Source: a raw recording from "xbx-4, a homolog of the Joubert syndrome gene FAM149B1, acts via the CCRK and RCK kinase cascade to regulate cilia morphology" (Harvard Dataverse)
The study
The authors film GFP-tagged XBX-4, the worm homolog of the Joubert syndrome protein FAM149B1, in sensory cilia of live C. elegans, in wild type and in dyf-18 mutants (DYF-18 is the worm CCRK kinase). Three reporters cover AWA, amphid and phasmid neurons.

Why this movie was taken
The collection was made to draw kymographs and measure particle velocities. All recordings were deposited, including those filed as not moving or discarded, so movement should not be assumed. This is a wild-type head imaged at the cilia of the AWA olfactory neuron. Grey is XBX-4::GFP (488 nm), from a gpa-4-derived AWA promoter (inferred from the file name); dendrites and autofluorescence may also appear. One panel, single plane, 512 x 512 px, 0.133 µm per pixel; 84 frames, 0.262 s apart, 0 to 21.8 s. Each frame averages 3 raw frames taken 87.5 ms apart. Lightly smoothed, fixed contrast, gamma 0.5 (brightest spots may clip), no bleach correction. Probably motion-aligned: shifting black edges and whole-image jumps or rotations can be artefacts. No stimulus is recorded; age, immobilisation and orientation are unknown.

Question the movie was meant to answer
Does XBX-4::GFP move along the AWA cilia in wild type, and if so, in which direction and how fast?

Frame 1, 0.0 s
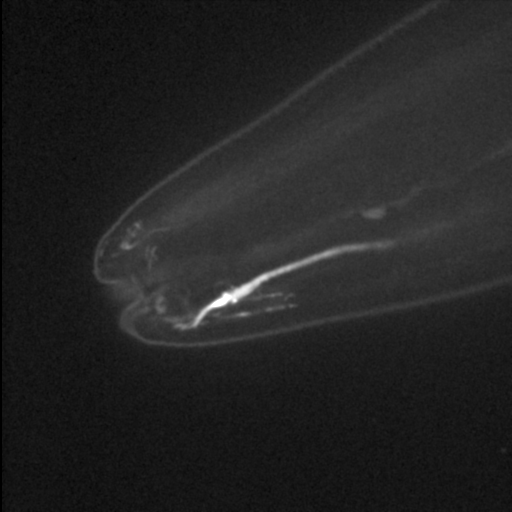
The AWA olfactory neuron detects attractive odours such as diacetyl with a cilium at the tip of a long dendrite. From other work, this cilium starts as a single stalk and splits into a tree of fine, microtubule-based branches that spread into the neighbouring dorsal and ventral lips, wrapped by the sheath glia [PMC3965213]. Cilia make no protein of their own, so intraflagellar transport (IFT) supplies them: kinesin-2 motors carry trains outward and dynein returns them, typically at about 0.5 to 1.5 µm/s in worm cilia. Kinases including DYF-18/CCRK influence this traffic. The experiment asks whether XBX-4 travels in this way.

Here one AWA dendrite runs forward to the nose, filled with XBX-4::GFP and widening into a very bright ending, probably the ciliary base. From there a tapering process about 5 µm long, probably the stalk, continues to finer processes at the lip. XBX-4 also marks thin filaments that run backward beside the dendrite for roughly 10 µm, with uneven patches along them. They may be ciliary branches that turn back, or branches of the periciliary compartment, of which wild-type AWA can have up to four [PMC11593760]. The patches could be transport trains, stationary accumulations or segments dipping out of the focal plane. The fainter second process with a swelling may be the opposite AWA's dendrite.

XBX-4 therefore reaches beyond the base, but one frame cannot show movement. The stalk is the likeliest place to catch it, since an IFT-train protein in AWA was seen moving there and only very rarely in thin branches [PMC11593760]; near-saturated signal at the base could still hide particles.

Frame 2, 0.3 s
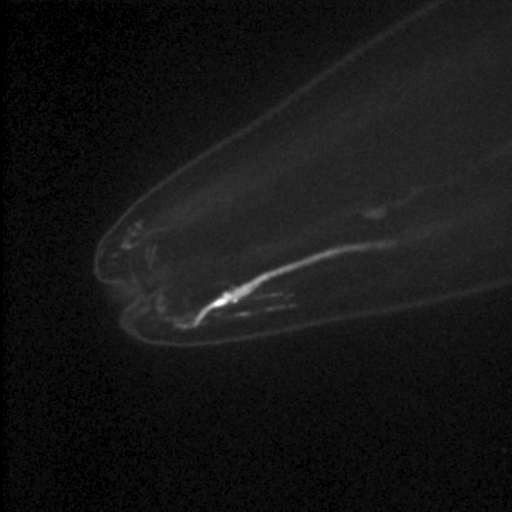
XBX-4 holds its position in the AWA ending over this quarter second. The brightest patch on the lower thin filament, the weaker patches farther back and the filament tips all stay in place relative to the dendrite. A train moving at 0.5 to 1.5 µm/s would advance only about 0.13 to 0.4 µm, or one to three pixels, so fast transport would be barely detectable and slow transport could be missed. The persistent patches are probably local accumulations or segments lying better in focus, but one interval cannot rule out moving trains.

The whole head dims, including cuticle and background, so this is an illumination or bleaching effect rather than XBX-4 leaving the cilium. With less clipping, XBX-4 appears most concentrated just forward of a knobby junction, while the swollen dendrite end behind it is dimmer. The peak may therefore lie in the proximal cilium, with the base at or near that junction, though no marker here confirms the boundary.

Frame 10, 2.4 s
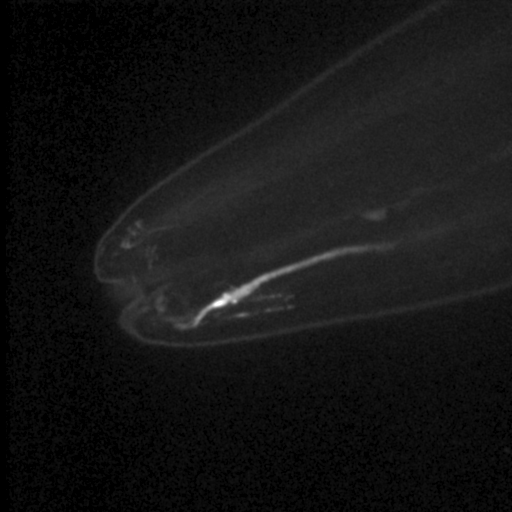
XBX-4 keeps the same distribution in the AWA ending for two seconds, so its brightest accumulations are not travelling at IFT speed. At 0.5 to 1.5 µm/s, a train would cover about 1 to 3 µm in this time, a clear shift along filaments roughly 10 µm long. Yet the strongest patch on the lower thin filament, the broken segments behind it and the filament ends all stay within about 0.15 µm of their places relative to the ciliary base. Their small changes in brightness do not form a progression in either direction. In the stalk, where AWA traffic is likeliest, no directional change stands out yet either.

This strengthens the earlier reading of fixed accumulations or better-focused stretches of branch. XBX-4 may be held there on the axoneme or membrane, but the images cannot distinguish these. Fainter particles could still pass over this standing pool, and exchange of individual molecules would leave the pattern unchanged.

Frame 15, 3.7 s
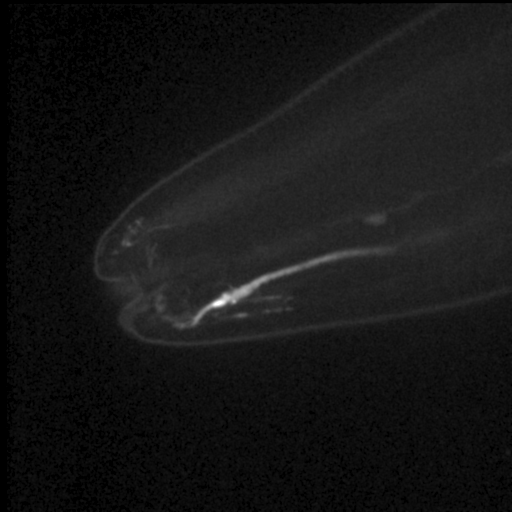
XBX-4 stays in the same places along the AWA cilium for another 1.3 s, so the standing pool still dominates what can be seen. A train at 0.5 to 1.5 µm/s would cover about 0.7 to 2 µm. Yet the strong patch on the lower thin filament moves no more than about 0.2 µm relative to the proximal peak, and the segments behind it and the filament ends keep their order and spacing. Slight brightening and fading within these segments does not pass from one to the next in either direction.

The dendrite, the swelling on the other process and the cuticle tilt together around the nose, which fits a small head movement or realignment rather than transport.

Persistence now over more than 3 s makes it likelier that these patches are retained XBX-4 or in-focus branch stretches. Sparse or dim trains passing over them remain possible, so this does not show that XBX-4 is immobile.

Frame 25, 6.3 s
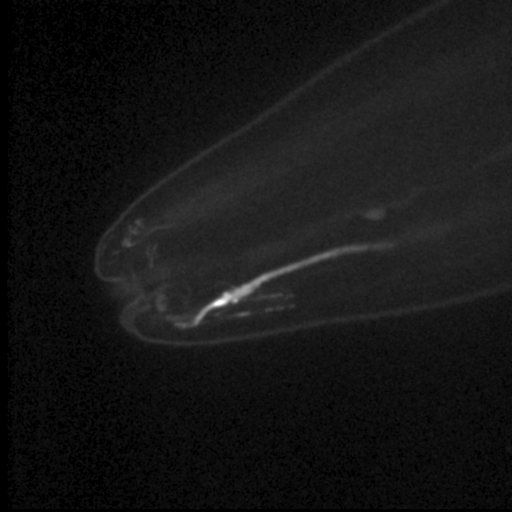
XBX-4 remains in its standing pattern along the AWA cilium, and no accumulation can be followed outward or back. Over these 2.6 s a train at 0.5 to 1.5 µm/s would cover about 1.3 to 3.9 µm, yet the strong patch on the lower thin filament stays within roughly 0.1 to 0.2 µm of its earlier distance from the proximal peak.

The upper filament now looks slightly more continuous and the lower patch a little weaker, without an ordered shift from one segment to the next. The dendrite and neighbouring swelling tilt again about the nose, and the fine structures at the lips change sharpness, so slight movement through focus probably explains these differences.

Across 6.3 s, even a train at 1 µm/s would have crossed most of a filament, which makes the main patches poor candidates for moving IFT cargo. They are more likely retained XBX-4 or in-focus branch stretches, while a dimmer mobile fraction remains untested.

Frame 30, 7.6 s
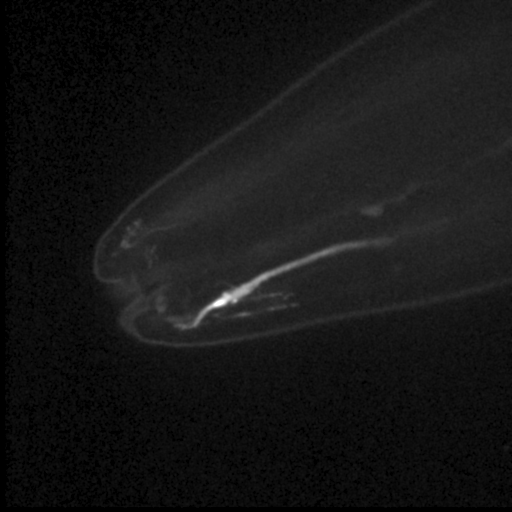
XBX-4 keeps its main standing pattern, while the thin filaments tilt slightly and the stalk gives the first hint of movement. From about 6.5 s, a slightly brighter band, only about 5% above the static signal, stands out just ahead of the proximal peak and edges outward by a few tenths of a micrometre. It could be XBX-4 leaving the base on IFT trains, but it is too brief and faint here to separate from a change in focus.

The strong patch on the lower filament stays at nearly the same distance from the proximal peak, whereas a train at 0.5 to 1.5 µm/s would have gone about 0.7 to 2 µm. Behind it, the separate segments and the far end shift backward together by about 0.3 µm, keeping their spacing, while the upper filament hardly moves lengthwise. Trains would slide along the filament and leave its end in place, so this is more probably the filament bending or tilting as the head rotates than cargo delivery or branch growth. The upper filament's end looks more beaded and slightly hooked, but this detail comes and goes. The neighbouring process also sharpens, which fits a change in depth and favours some of the gaps being out-of-focus stretches rather than lengths of branch lacking XBX-4.

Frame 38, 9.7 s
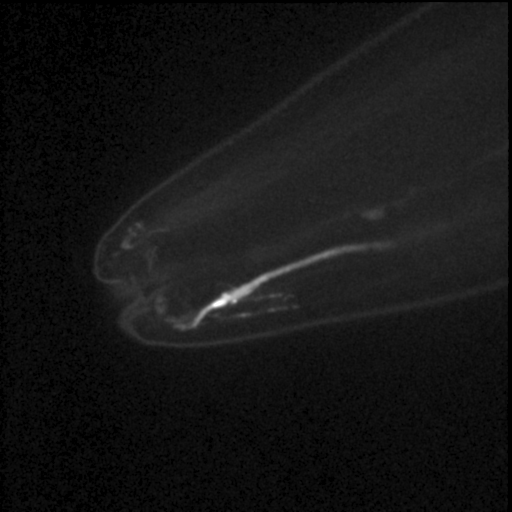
XBX-4 keeps its standing pattern, but in the stalk a faint brighter band now progresses outward, toward the lip. It moves from about 2 to a little over 3 µm along the stalk in these 2.1 s, at roughly 0.6 µm/s, within the range of kinesin-2 transport in worm cilia. This is probably XBX-4 carried outward on one or more trains. The head tilts in the same seconds, so a sweep of focus along the stalk remains possible.

In the lower thin filament a train would have covered about 1 to 3 µm, but the main patch stays within about 0.15 µm of its earlier distance from the proximal peak. The segments behind it, having drifted backward together to about 0.5 µm from where they began, now hold there and separate again into short pieces. The branch therefore shows no net growth or shortening beyond the tilt, and no ordered shift from one segment to the next.

The dendrite and the swelling on the neighbouring process shift together as the head tilts slightly about the nose, so this is tissue motion or realignment, not XBX-4 travelling along the dendrite.

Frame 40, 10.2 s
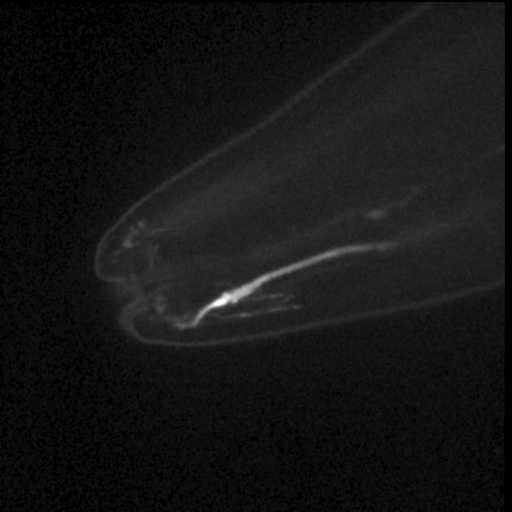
XBX-4 in the stalk probably continues outward: the faint band that left the base advances a few more tenths of a micrometre, toward the stalk's bend, in this half second. The step is small, but it falls on the same course and speed as before.

Along the thin filaments XBX-4 keeps its standing pattern, and the lower one again looks nearly continuous, as it did at 7.6 s. Its strong patch dims slightly but stays within about 0.1 µm of its earlier distance from the proximal peak. The segments behind the patch join up without a spot that can be followed between them, and the filament's slight apparent lengthening is no larger than the head's own shift, so it is not evidence of growth.

The neighbouring process also sharpens into a thin line on both sides of its swelling, as it did when the filament last joined up. This repeated pairing makes a small, reversible change in focus the likelier cause there, and suggests that XBX-4 lines much of the filament.

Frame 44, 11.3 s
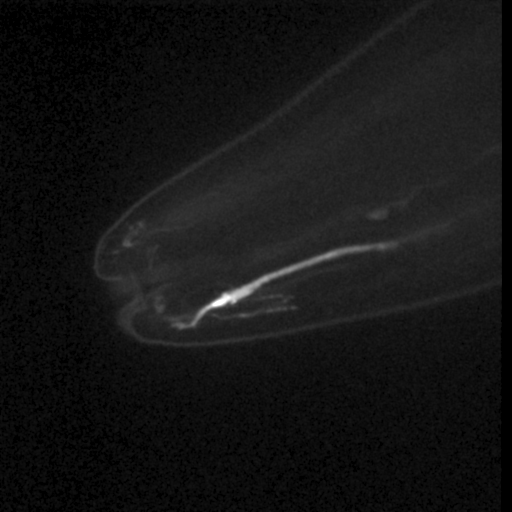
XBX-4's faint outward band reaches the end of the stalk by about 11 s and is lost near the bend. From 6.5 s it covered about 2.4 µm at an average of 0.6 µm/s, which fits anterograde IFT, while no comparable inward track appears. It is one weak track only about 5% above the standing pool, and the head was tilting, so it is probable rather than certain transport.

No particle can be followed along either thin filament. A train at 0.5 to 1.5 µm/s would have gone about 0.5 to 1.6 µm in this 1.1 s, yet the patch on the lower filament stays within roughly 0.2 µm of its earlier distance from the proximal peak. The filament's far end looks a few tenths of a micrometre shorter, much like its earlier apparent lengthening, so neither indicates branch growth or loss.

Depth is probably still changing. The neighbouring process becomes traceable farther back from its swelling, along a fixed kinked course, while the dim rear stretch of the AWA dendrite also becomes easier to follow. The swelling itself does not travel, so this looks like more of the neurite coming into focus rather than XBX-4 moving along it. At the lip, the process beyond the stalk now resolves into two fine ends, probably branches already present.

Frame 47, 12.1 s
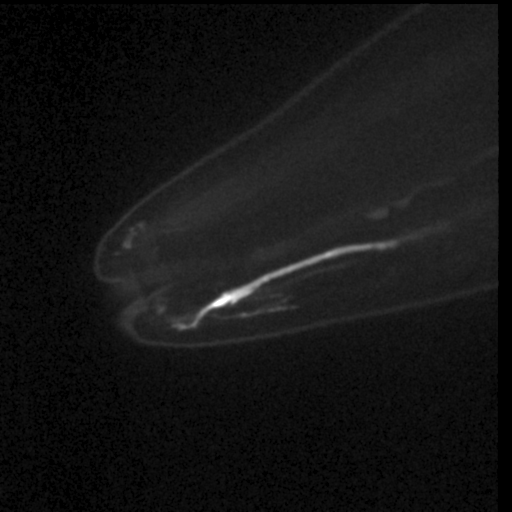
XBX-4 still keeps its standing pattern along the AWA cilium, and no particle can be followed outward or back. A train at 0.5 to 1.5 µm/s would have gone about 0.4 to 1.2 µm in this 0.8 s, while the patch on the lower filament stays within about 0.2 µm of its earlier distance from the proximal peak. The upper filament dims and blurs along its length as the lower one stays traceable, so the two probably lie at slightly different depths.

Other neurites sharpen at the same time. A second, smaller thickening stands out just behind the neighbouring process's swelling, but it brightens in place at the existing kink instead of splitting off and moving. A very faint line beside the AWA dendrite, barely visible before, becomes clearer over several micrometres. It may be another ciliary branch or a neighbouring neurite. Opposite changes across structures favour a small change in focus over cargo delivery; dim trains remain possible.

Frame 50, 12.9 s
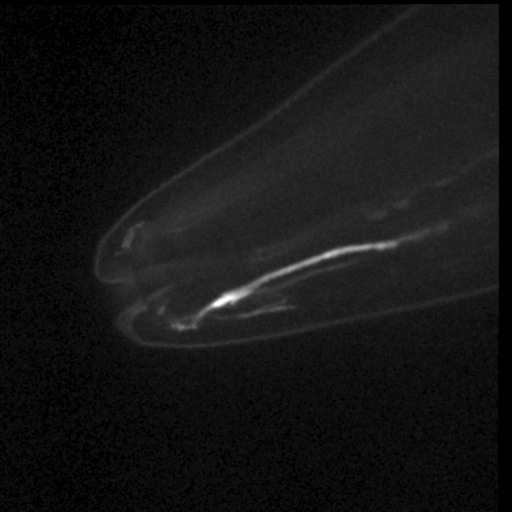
XBX-4 shows no followable movement in this interval, but a different depth now reveals more of the ending's layout. The strong patch on the lower filament fades almost into the line around it without passing its signal forward or back, and the upper filament nearly disappears. A train at 0.5 to 1.5 µm/s would have gone about 0.4 to 1.2 µm, yet no spot makes an ordered shift of that kind. The patch was therefore probably, at least in part, a well-focused stretch rather than a firmly held accumulation.

Toward its far end, the lower filament now looks forked, with a fine tine about 3 µm long ending at the hooked spot. That hooked end, earlier assigned to the upper filament, may instead belong to this tine, which could be a side branch or a third strand crossing at a slightly different depth.

The front of the stalk dims by about a quarter as fine processes at the lip and the rear of the dendrite sharpen, so the ending is tilting through focus. The faint line beside the dendrite sharpens and can be traced forward toward the ciliary base. It may be a ciliary branch, a branch of the periciliary compartment or a neighbouring neurite. The other process's swelling dims at the same time, consistent with refocusing.

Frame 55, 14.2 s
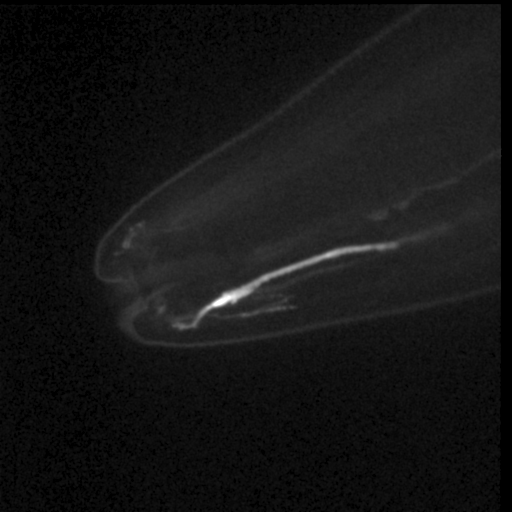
XBX-4 still shows no followable movement along the thin filaments, but their layout becomes clearer: as the upper filament returns to view, the tine of the apparent fork stays beside it as a separate strand. The upper filament reappears on its old course, while the fading tine still runs from the lower filament toward the hooked spot, a little over half a micrometre below the upper line. The hooked end therefore probably belongs to this third strand rather than to the upper filament. It may be a side branch of the lower filament or a neighbour crossing it; a single plane cannot decide. Nothing detaches or rebuilds, so the fork's coming and going reflects depth rather than remodelling.

A train at 0.5 to 1.5 µm/s would have gone about 0.7 to 2 µm, yet the filament ends keep their places and no spot advances in either direction. The line beside the dendrite fades while the neighbouring process sharpens into a continuous kinked neurite behind its swellings, again favouring refocusing over redistribution of XBX-4. Dim trains in the thin filaments remain possible.

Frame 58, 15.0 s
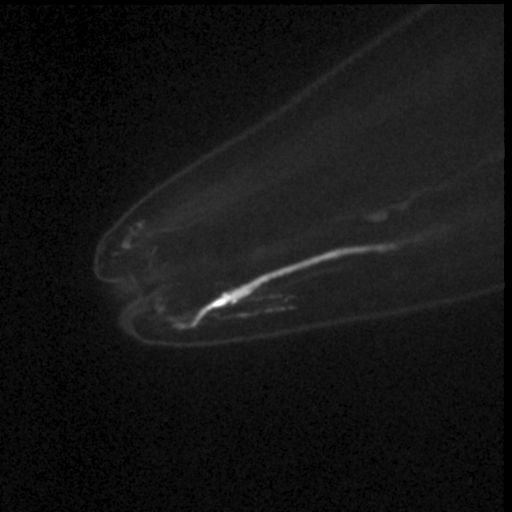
XBX-4 still shows no followable movement along the thin filaments, and the upper filament regains its earlier brightness, traceable forward almost to the swollen ciliary base and running separately beside the lower one. The tine that joined the lower filament to the hooked end drops out of view, leaving that end isolated at the rear, as it was at the start. The lower filament, more continuous a moment ago, breaks into short segments again, yet its patch and far end stay put. A train at 0.5 to 1.5 µm/s would have gone about 0.4 to 1.2 µm, and no spot makes that shift in either filament.

The neighbouring process's swelling brightens in place while the neurite behind it fades, the reverse of the preceding change. The line beside the AWA dendrite also keeps fading. A small change in depth or tilt explains these mixed changes better than XBX-4 draining from the neurite into the swelling, since no signal travels between them. Dim trains remain possible, particularly in the newly visible upper filament.

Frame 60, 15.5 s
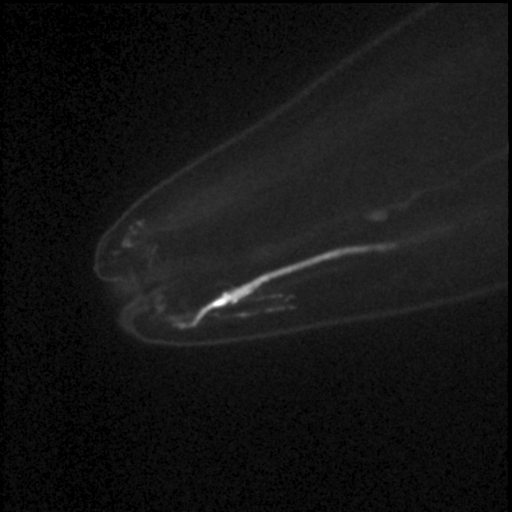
XBX-4 shows no followable movement along the AWA cilium over this half second. The patch on the lower filament and the ends of the filaments hold their places relative to the ciliary base. A train at 0.5 to 1.5 µm/s would have gone only about 0.25 to 0.8 µm, so the interval adds little by itself. The upper filament stays traceable beside the lower one, with the hooked end in place behind it.

In the neighbouring process, the swelling dims slightly and the thickening just behind it fades, while a faint line appears ahead of it toward the nose. A bend farther back brightens briefly. If that were XBX-4 moving from the thickening, it would have gone more than 2 µm in about a quarter second, far faster than IFT. The neurite is more probably tilting through focus, and the forward line is probably its existing continuation. Dim trains remain possible.

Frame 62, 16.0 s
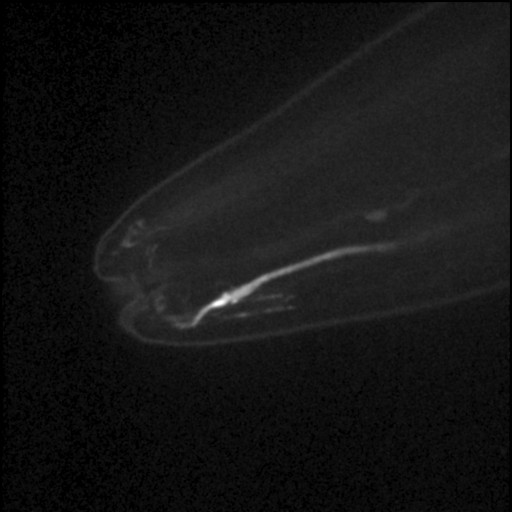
XBX-4 still shows no followable movement along the AWA cilium in this half second. The main patch on the lower filament, the segments behind it and the ends of the filaments keep their places relative to the ciliary base. The hooked end dims a little without passing signal along the branch. Transport at 0.5 to 1.5 µm/s would give a shift of only about 0.25 to 0.8 µm, so this is again a weak test by itself.

In the neighbouring process, the kinked neurite behind the swelling stays traceable at 15.8 s, then fades along several micrometres by 16.0 s, while the faint line ahead of the swelling persists on the same course. That supports the forward line being an existing part of the neurite. The swelling neither travels nor clearly brightens, and fine structures at the lips change sharpness as well, so a slight tilt through focus is likelier than XBX-4 draining forward. Dim trains in the thin filaments remain possible.

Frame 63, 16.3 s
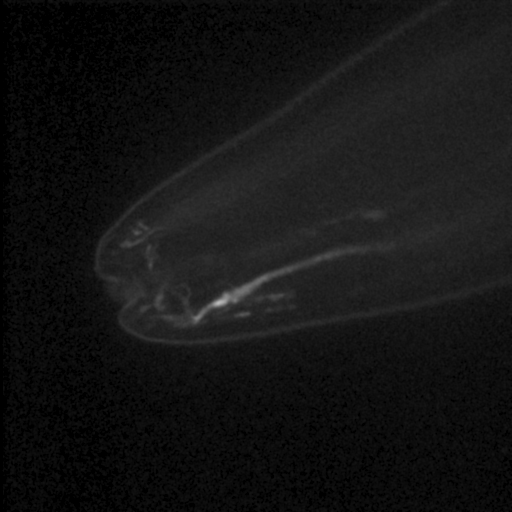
The AWA ending shifts abruptly in depth, and XBX-4 still shows no movement that can be followed. Within a quarter second the proximal peak loses about half its signal and the front of the stalk about a third, far more than the surrounding head, while fine structures at the lips sharpen. A faint strand appears from the stalk's bend, reaching about 4 µm and curling back at its tip. A branch could not grow that fast, and a trace of it was already visible just before, so an existing structure has come into focus. It is probably a ciliary branch, since other wild-type AWA endings in this collection bear similar curled branches at the same bend; autofluorescence is not excluded.

The thin filaments respond unequally. The lower filament's patch stays distinct and in place while the segments behind it fade, and part of the upper filament brightens where it already lay. The lower filament therefore probably slopes through the focal plane, which supports reading its patch as partly a matter of depth. In the neighbouring process, the swelling dims and more of the line ahead of it emerges, with a faint thickening. A train would have advanced only 0.13 to 0.4 µm, so the interval barely tests transport.

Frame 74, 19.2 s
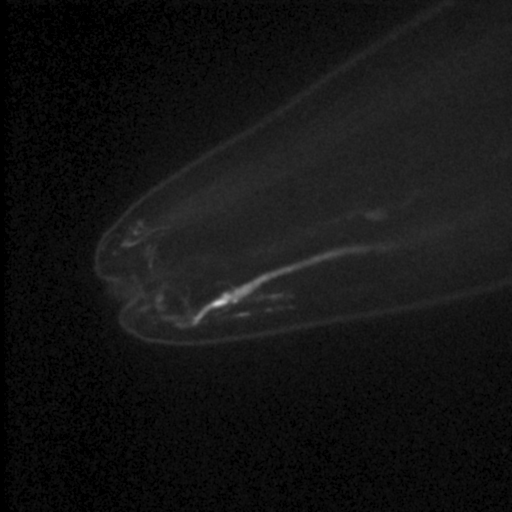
The AWA ending comes partway back into focus, and XBX-4 still shows no followable transport. The proximal peak and front of the stalk, dimmed at 16.3 s, stay dim until about 18.3 s and then begin to recover; by 19.2 s the peak has regained about 60% of its brightness before the shift. The curled strand at the stalk's bend stays in place as a loop until about 18.6 s, then fades along its length. This opposite change supports an existing structure passing through focus, probably an AWA branch. The peak's recovery also argues that its dimming was not mainly bleaching or XBX-4 leaving.

A train at 0.5 to 1.5 µm/s would have gone about 1.4 to 4.3 µm, a stronger test than the last few intervals. Yet the patch and rear segments of the lower filament, and the brightest stretch of the upper one, keep their positions relative to the ciliary base. In the neighbouring process, the swelling softens while the neurite behind it faintly reappears, again fitting a depth change. Dim trains remain possible.

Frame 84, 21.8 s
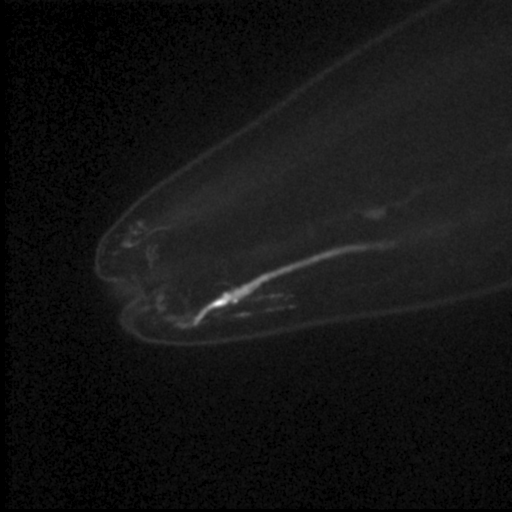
XBX-4 ends the recording in the standing pattern with which it began, and no particle can be followed in either direction in these last seconds. A train at 0.5 to 1.5 µm/s would have covered about 1.3 to 3.9 µm in these 2.6 s. Yet the lower filament's patch stays within roughly 0.1 µm of its earlier distance from the ciliary base, and the filament ends hold their places. The lower filament's rear segments partly join and its end brightens, while the upper filament becomes more beaded, without an ordered shift along either. The proximal peak settles at about three quarters of its brightness before the shift at 16.3 s, through incomplete refocusing, some bleaching or both.

In the neighbouring process, the neurite behind the swelling sharpens as the line ahead of it fades, the reverse of the change at 16.3 s, which again fits a tilt through focus.

Over 21.8 s, the visible XBX-4 is therefore mostly a persistent pool in the dendrite ending, stalk and thin filaments. The one sign of travel is the faint outward band in the stalk between about 6.5 and 11 s, at roughly 0.6 µm/s. In the filaments, neither movement nor true immobility is shown.

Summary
AWA senses odours through a branched cilium at its dendrite tip, which other work shows is built and supplied by IFT. In this movie XBX-4::GFP fills the end of the dendrite, peaks just forward of a knobby junction (probably the ciliary base) and continues into a stalk-like process. It also marks thin, backward-running filaments, either ciliary branches that turn back or branches of the periciliary compartment.

From 0 to 12 s the main patch and the filaments' order hold, apart from a reversible tilt that carries the rear of the lower filament about 0.5 µm backward as a unit. Between about 6.5 and 11 s a faint brighter band moves outward along the stalk. Between about 12 and 15 s the upper filament fades and returns, while a fine third strand appears beside the lower one and fades, too fast for remodelling and probably a change in depth. At 16.3 s the ending dims abruptly and a curled strand, probably a ciliary branch, appears by the stalk. From about 18.3 s the ending partly recovers and the strand fades, again fitting refocusing. At 21.8 s the original pattern remains. XBX-4 is therefore mostly a persistent pool, with probable weak outward traffic in the stalk.

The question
The movie gives a tentative yes for the stalk. One faint band, only about 5% above the standing signal, travels outward about 2.4 µm at roughly 0.6 µm/s, within the usual range of kinesin-2 transport. It exceeds what the same measurement finds when the frames are shuffled, no comparable inward track appears, and the dendrite shows no such band. But it is a single weak track, and the head tilts in the same seconds, so a sweep of focus is not excluded. Stalk traces from two noisier wild-type recordings gave no equally clear band.

The thin filaments give no direction or speed. At 0.0, 6.3, 15.5 and 21.8 s the lower filament's patch and the filament ends sit in the same positions relative to the ciliary base, whereas a train would cross 10 µm in about 7 to 20 s. The main patches are not travelling cargo, though dim or rare trains could be missed. This fits other work in AWA, where an IFT-train protein was seen moving in the stalk and only very rarely in thin branches [PMC11593760]. Immobility is not shown.

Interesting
1. A faint outward band in the stalk. XBX-4 may ride outward on IFT trains over a large static pool. I am moderately unsure, because of its weakness and the tilt. Test: two-colour imaging with an IFT protein such as OSM-6, and photobleaching of the stalk to lower the standing signal.

2. Proximal enrichment. XBX-4 peaks just forward of the knobby junction, suggesting retention near the base. I am moderately sure of the peak, less of its compartment, since cilium thickness or clipping could contribute. Test: unclipped z-stacks with transition-zone and membrane markers, plus FRAP to measure turnover.

3. Beaded, stable filaments of uncertain origin. XBX-4's patches recur in place, though gaps sometimes fill (7.6, 10.2 and 12.9 s), and a third strand ending in a hook lies between the upper and lower filaments. I favour focus for the gaps and am unsure about the main patch. Wild-type AWA can carry up to four branches from the periciliary compartment [PMC11593760], so these filaments need not be cilium. Test: fast volumetric imaging with axoneme and transition-zone markers.

